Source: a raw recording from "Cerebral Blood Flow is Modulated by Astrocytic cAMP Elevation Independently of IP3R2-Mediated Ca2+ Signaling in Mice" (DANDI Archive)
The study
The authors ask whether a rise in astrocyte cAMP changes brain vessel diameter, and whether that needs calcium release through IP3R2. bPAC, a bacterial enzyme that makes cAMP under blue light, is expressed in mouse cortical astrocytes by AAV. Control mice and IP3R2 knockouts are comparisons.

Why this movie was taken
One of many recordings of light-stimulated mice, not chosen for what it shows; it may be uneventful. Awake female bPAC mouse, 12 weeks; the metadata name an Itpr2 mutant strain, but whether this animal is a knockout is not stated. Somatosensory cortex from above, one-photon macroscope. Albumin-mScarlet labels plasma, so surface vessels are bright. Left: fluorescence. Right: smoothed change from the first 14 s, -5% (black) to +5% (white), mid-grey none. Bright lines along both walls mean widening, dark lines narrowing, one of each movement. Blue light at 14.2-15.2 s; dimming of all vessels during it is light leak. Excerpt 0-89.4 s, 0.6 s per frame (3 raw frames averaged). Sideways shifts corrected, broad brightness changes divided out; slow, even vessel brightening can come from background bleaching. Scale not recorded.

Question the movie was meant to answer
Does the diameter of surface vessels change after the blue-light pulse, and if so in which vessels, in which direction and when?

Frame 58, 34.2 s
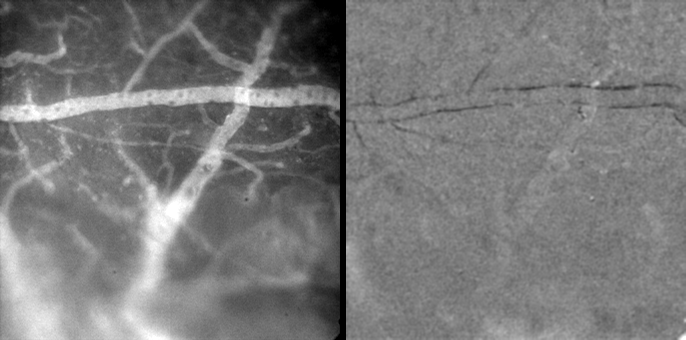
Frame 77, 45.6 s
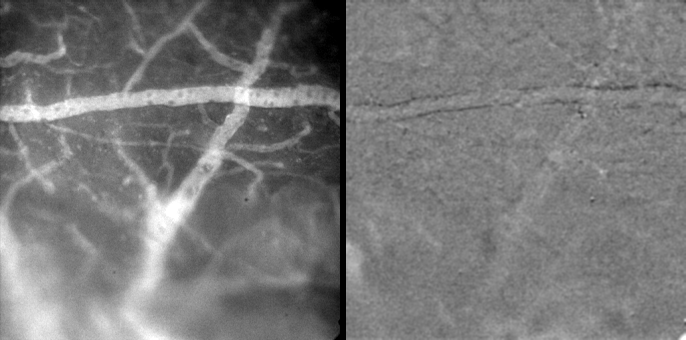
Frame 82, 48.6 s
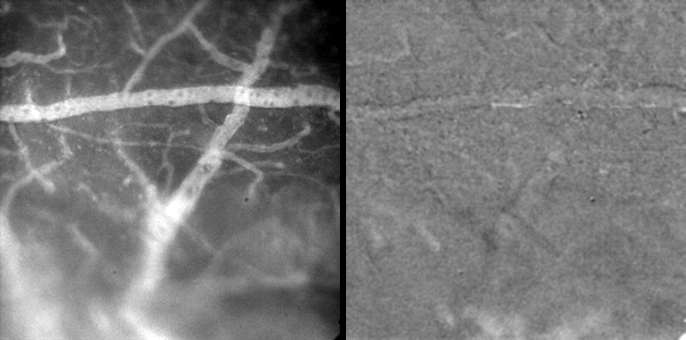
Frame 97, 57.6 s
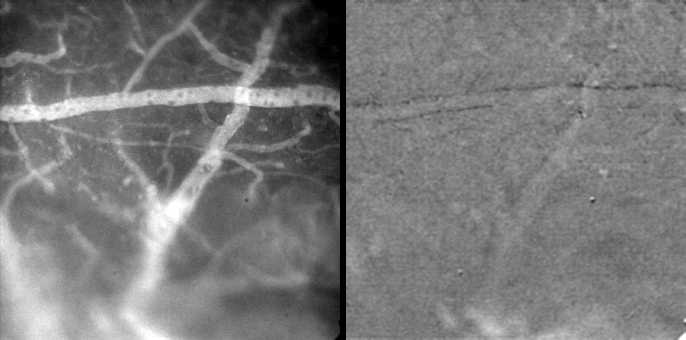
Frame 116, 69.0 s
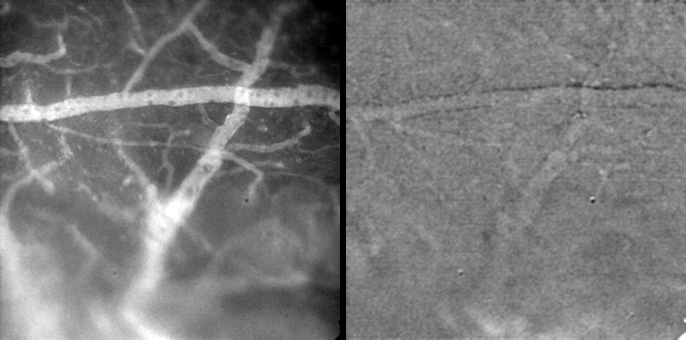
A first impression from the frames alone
Slow, waxing and waning constriction of one vessel tree after the pulse, opposite in direction to the dilation seen in other bPAC mice. Frames: paired dark wall lines on the long vessel run from about 25 to 46 s and return at 61-68 and 78 s, with branches darkening too, while the trunk shows no dark pair. This outlasts the 1-2 s swings before the light. Known: arteriolar muscle sets tone, and venules mostly follow passively. Inference: delayed astrocyte signalling with constrictor sign, altered signalling if the animal lacks IP3R2, or muscle tone rising as arousal falls. A 14 s baseline cannot exclude slow vasomotion.

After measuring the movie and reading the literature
Slow, slight artery narrowing after the light pulse
In one recording from one mouse, a surface vessel that is probably an artery widened briefly at a light flash and then stayed about 2-3% narrower for about a minute, but with one flash and only 14 s of earlier footage nothing shows that the flash or the light-driven astrocyte signal caused the narrowing.

Tests that would decide the cause cannot be run here: repeated pulses in this field, light-free stretches of this vessel, genotype, expression, pupil and locomotion. So I answer 'cannot tell'.

What is seen is a small narrowing of one vessel, probably an arteriole. At 25-46 s, 68 of 71 sections were more than 1% narrower and both walls moved inward in 66; only 2 of 27 trunk sections narrowed so far. The mean was 2.4-2.8% by segment, and 2.4-2.7% at 55-79 s. The caliper recovered imposed changes and other thresholds agreed. The claim of a whole vessel tree is not supported: branches stayed within noise or their pre-light swings, and far-end branches did not narrow.

The first reader passed over a fast dilation at the pulse, up to about 7% in the right segment, and another at 83-86 s without light. Before any light, at 3 s, the vessel was briefly 1.9% narrower than the reference. The zero level therefore matters: the later narrowing is 2.0% against 0-6 s but 3.15% against 7-14 s. Averaging and brightness correction would not readily move both walls inward, but the excerpt hides the 51 s before it and its 14 s reference could exaggerate the change.

Among 29 segments in five other movies, only three fell by 1% or more, all in this animal's other field and none by 2%. They shrink to 0.45-0.96% against that movie's first 8 s. Arterioles in two other bPAC animals widened by 2.4-9.5%, and a weak vessel in a third by 3%. The one control widened sharply at the pulse without later sustained narrowing.

My preferred account is spontaneous drift in arteriolar tone (about 60%). It fits the mixed reference and the light-free re-dilation, and width covaried with image motion. But the motion link fell to r = 0.28 (p = 0.056) without the last event, was not significant in four other movies, and motion was no lower during the narrowing. Sham windows after 20 s did not reproduce the fall, and the smoothed pre-light dip was half as deep. Undershoot after a startle-like dilation (20%), artefact (10%) and a cAMP constrictor effect (10%, of which 8% for the novel reading as stated) remain.

The nearest paper opened, PMC10487464, used a very similar preparation with a different opsin and ascribed light-evoked dilation in controls to startle. What is left as new is one slow narrowing in one animal, cause unknown. The source paper could not be opened; the record gives no genotype.

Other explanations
1. Slow undershoot after the light-evoked, startle-like dilation, not needing bPAC: about 20%. For: it follows that dilation directly. Against: the one control dilated far more (peak near 19%) yet dipped only about 1.5% for 6.6 s and its two arterioles averaged +0.6 and +1.1% at 25-46 s; field 368 shows no clear pulse dilation. 
2. Astrocyte cAMP with constrictor sign, or signalling altered by loss of IP3R2: about 10%. For: onset after the pulse; weak same-sign change in the animal's other field; arterioles of the other bPAC animals went the other way (373 +4.5 to +9.5%, 375 +2.4 to +3.0%, 364 one weak vessel +3%). Against: one animal, unknown genotype, partial narrowing before light, 368 close to drift; the source title reports independence from IP3R2-mediated calcium signalling. 
3. Measurement artefact: about 10%, because inert vessels drift by up to about 1%. Against: inward movement of both walls in 66 of 71 sections, threshold independence, reversal at 83-86 s. 
Side inference, untested: lack of the delayed dilation in this animal could mean weak bPAC expression.

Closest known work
PMC10487464 (opened) is nearest. Same: albumin-mScarlet, thinned skull, awake mice, blue LED; arterioles dilate transiently, also in controls (17.9 +/- 1.2%, 14 arterioles, 5 mice), which the authors ascribe to startle; spontaneous diameter dynamics. Differs: Optoα1AR (Gq), not bPAC; no minute-long narrowing in the passages read. 
PMC12096159 (opened in passages): spontaneous arteriole vasomotion near 0.1 Hz in unanaesthetised mice; faster than this plateau. 
PMC5290324 (abstract only): light alone dilates vessels of naive mice; opposite sign. 
Left as new: only a single roughly 60 s, 2-3% narrowing after the fast dilation in one bPAC animal, with no demonstrated cause.

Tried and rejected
Sideways movement: rejected. Gross defocus: unlikely; regional sharpness changed by up to about 10%, mostly upward. Threshold choice: rejected for the long vessel. Shared later timing in the two fields of this mouse: r = 0.06, 95% limit 0.29. Narrowing as a general post-pulse feature: rejected in the control opened. 
WENT AGAINST MY READING: sham pseudo-baselines did not reproduce the fall (overlapping, after 20 s only, so they cannot include the pre-light state); no drop in image motion during the narrowing, and the motion link is weak without the final event and not significant in the 4 other movies tested; smoothed pre-light minimum is only half the later depth. 
PROCESSING: the right panel and fluorescence are normalised (broad brightness divided out), frames averaged 3 to 1 and resized, which could distort brightness and fine branches but does not readily give inward shifts of both walls in one vessel. The EXCERPT is the serious limit: raw frames 255-704 of 1600, with about 51 s before it unseen, and a 14 s reference that sets zero.

